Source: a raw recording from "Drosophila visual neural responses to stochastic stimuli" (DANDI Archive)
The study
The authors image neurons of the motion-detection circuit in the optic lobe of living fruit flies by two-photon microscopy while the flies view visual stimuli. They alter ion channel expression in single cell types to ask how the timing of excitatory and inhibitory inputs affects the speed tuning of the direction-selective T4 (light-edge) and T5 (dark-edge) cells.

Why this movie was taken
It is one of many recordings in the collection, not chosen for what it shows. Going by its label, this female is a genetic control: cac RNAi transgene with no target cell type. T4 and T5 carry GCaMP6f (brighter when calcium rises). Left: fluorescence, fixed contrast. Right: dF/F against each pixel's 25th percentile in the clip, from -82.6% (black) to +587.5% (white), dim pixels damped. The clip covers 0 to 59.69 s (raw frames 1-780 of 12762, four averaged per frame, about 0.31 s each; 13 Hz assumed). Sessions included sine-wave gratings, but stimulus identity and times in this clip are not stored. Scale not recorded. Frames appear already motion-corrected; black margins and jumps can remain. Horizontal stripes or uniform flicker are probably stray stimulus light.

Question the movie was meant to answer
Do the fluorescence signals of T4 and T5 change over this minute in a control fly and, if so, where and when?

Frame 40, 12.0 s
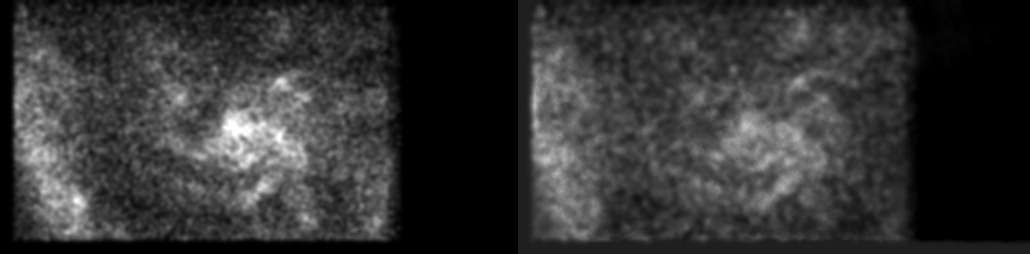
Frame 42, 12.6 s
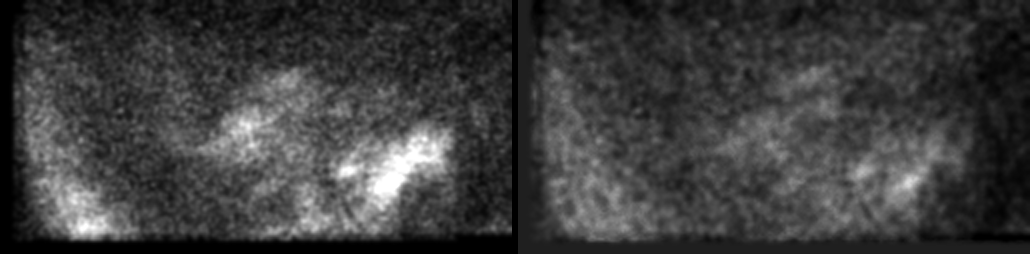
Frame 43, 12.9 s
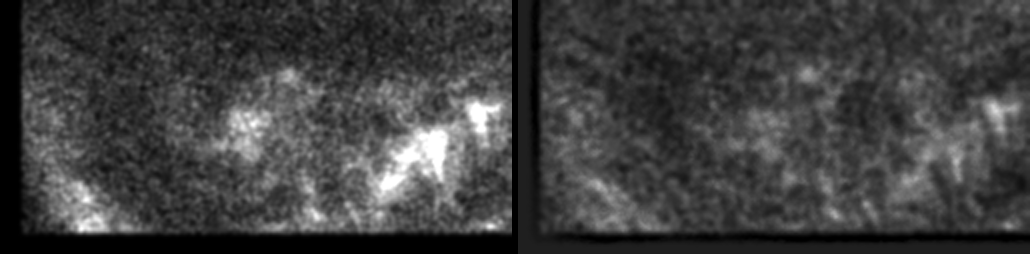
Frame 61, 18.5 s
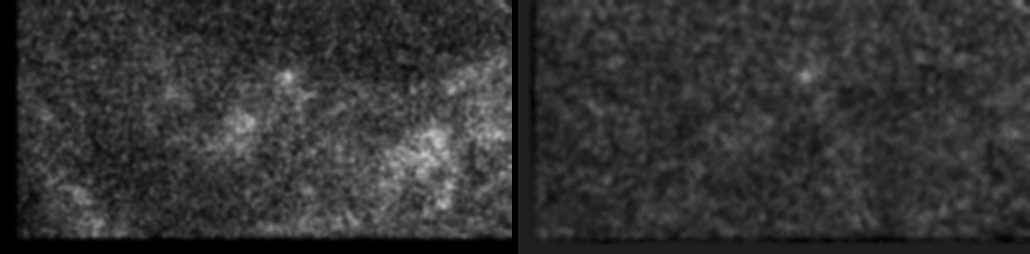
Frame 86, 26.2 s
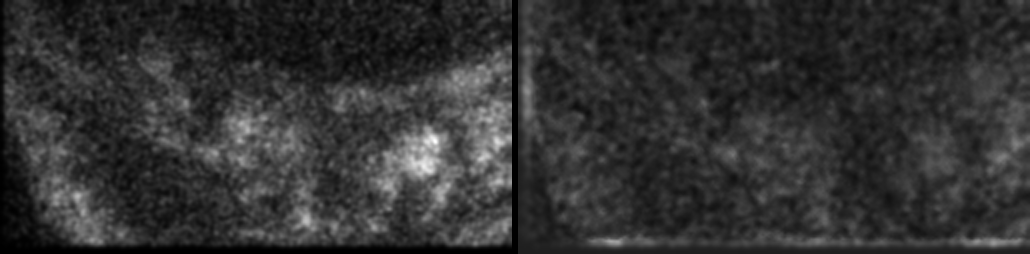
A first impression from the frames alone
The lost quarter of the field may be a real displacement that was corrected, not a failed alignment. Seen: the cut falls at nearly the same place each time, while the outer band, central cluster and lower-edge spot stay within about 1-2% of their places. Inference: if a wrong shift had been applied to a stationary brain, the visible tissue should jump by about a quarter of the field. Tissue in register with one margin empty is what a correct shift of a truly displaced frame produces. This weakens the notes' explanation. The nearly constant size is odd for free movement and could reflect a stereotyped behaviour, a scanner offset or a masking rule.

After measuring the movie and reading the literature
Missing field edge is an alignment artefact
A quarter of the picture vanishes in three brief moments because already aligned frames were out of place and the movie makers slid them back; the scanned window's other edges show that the brain itself had hardly moved.

The decisive test, looking at frames before registration, cannot be run here. What can be tested goes against a real displacement.

The first reader saw correctly that at about 12, 35 and 59 s the right quarter of this optic lobe recording goes black or dim while visible T4/T5 tissue stays in place. Five of 195 averaged frames lose 55-62 of 256 raw columns; five more mix cut and uncut raw frames. In the five full cuts tissue matches the movie median within 4 px, by a measurement that recovers an imposed 57 px jump as 54-55 px.

The proposed meaning, a brain that moved and was correctly put back, fails on the edges of the scan. Small routine corrections leave a thin empty strip at the left, where the scanned window ended. One 60 px correction would push that edge off the canvas: in a control, it survived in 0 of 152 frames. It is present, within 3 px of its neighbours, in 6 of 6 cut frames; a slide out and back keeps it in 152 of 152. The strip is empty rather than dim tissue. So the window was truncated, not moved. The record says why: registered frames were moved back and their lost parts left black. Tissue is in register because of that repair.

The averaging of four raw frames explains the half-dim margins, and the move-back explains the black ones. Both come from making the movie; neither is calcium signal. dF/F of -82% in the lost zone is missing data and should be masked.

Missing parts recur in two of five other flies. In rec_15983070 the opposite edge survives in 8 of 8 right-loss and 27 of 27 top-loss frames, though in 4 of those 8 it is 5-6 px from its neighbours, so small real motion may be present there. Left and bottom losses, and all 12 cut frames of rec_15982234, cannot be tested. The claim therefore covers this movie and part of one other.

Untested: what misled the alignment, and that the authors' software did so. Cuts fall in bright periods, but there are only three episodes; simulated alignments did not fail the same way, and another fly has cuts without an obvious bright event. A shift limit of a quarter field would explain the constant size (61-65 px), as conjecture. Small real movement as trigger is not excluded.

The source paper could not be opened. The nearest paper opened, PatchWarp, already notes that changing calcium signals can affect frame-template correlation. Nothing biologically new remains.

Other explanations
1. Real displacement of about 60 px, correctly corrected (the first reader). For: tissue in register, one side empty. Against: it predicts no left edge; the edge is there in 6 of 6 frames, and the single-slide control gives 0 of 152; the record states a move-back. About 2%. In rec_15982234 pixels alone cannot exclude it.
2. Masking after registration with no shift. For: it would also keep the left edge, so the edge test does not exclude it. Against: the record describes a move-back, and cut side and size vary. About 2%.
3. Scanner offset for some raw frames. Against: same edge argument as rival 1. About 1%.
4. Small in-plane or axial brain movement or deformation as the trigger only. For: match to the median falls to r 0.63, 0.57 and 0.70 in frames 112-114; frames 63-66 of rec_15983070 show a scan edge about 5 px from its neighbours. Against: calcium changes would also lower r; there is no second channel. Not excluded, about 30%.

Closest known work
Nearest opened: PMC9142688 (PatchWarp, passages opened). Same: says changing calcium signals can affect the correlation between template and frame, and that its warp step can fail with few shared landmarks. Differs: mouse cortex; no quarter-field jumps or moved-back frames in the passages read. Nothing biological is left as new here.
PMC9088923 (passages opened): two-photon motion correction in mice; uneven background may make classical feature-based methods fail; no such case.
PMC10522332 (passages opened): T4/T5 grating imaging at 930 nm, 6-13 Hz; no registration failure in the passages read.
PMC12214772 (passages opened): real brain motion of about 100 um in crawling larvae; a different preparation.
PMC5559509: seen in search results only, not opened.

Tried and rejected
Against or not supporting my reading: (a) simulated rigid alignment (raw, zero-mean, phase; quarter-field limit) gave shifts of 0-5 px in the 5 filled frames, so it did not reproduce the failure; unfilled frames gave 62-64 px in raw mode, but their black area drives that and the search was capped at 64. (b) No secondary correlation peak near 57 px. (c) In rec_15983070, 4 of 8 right-loss frames have the left edge 5-6 px from their neighbours. (d) 46 cut frames in two other movies have losses on sides where the test cannot be run (12 + 30 + 4, with overlap). (e) Cuts without an obvious bright event in rec_15982234. (f) Match to the median falls before the cut at frame 112, which would also fit real movement. Frame-level brightness p (about 1e-7) dropped: only 3 episodes. 'No uncut frame has both margins' dropped as partly built into the definition.

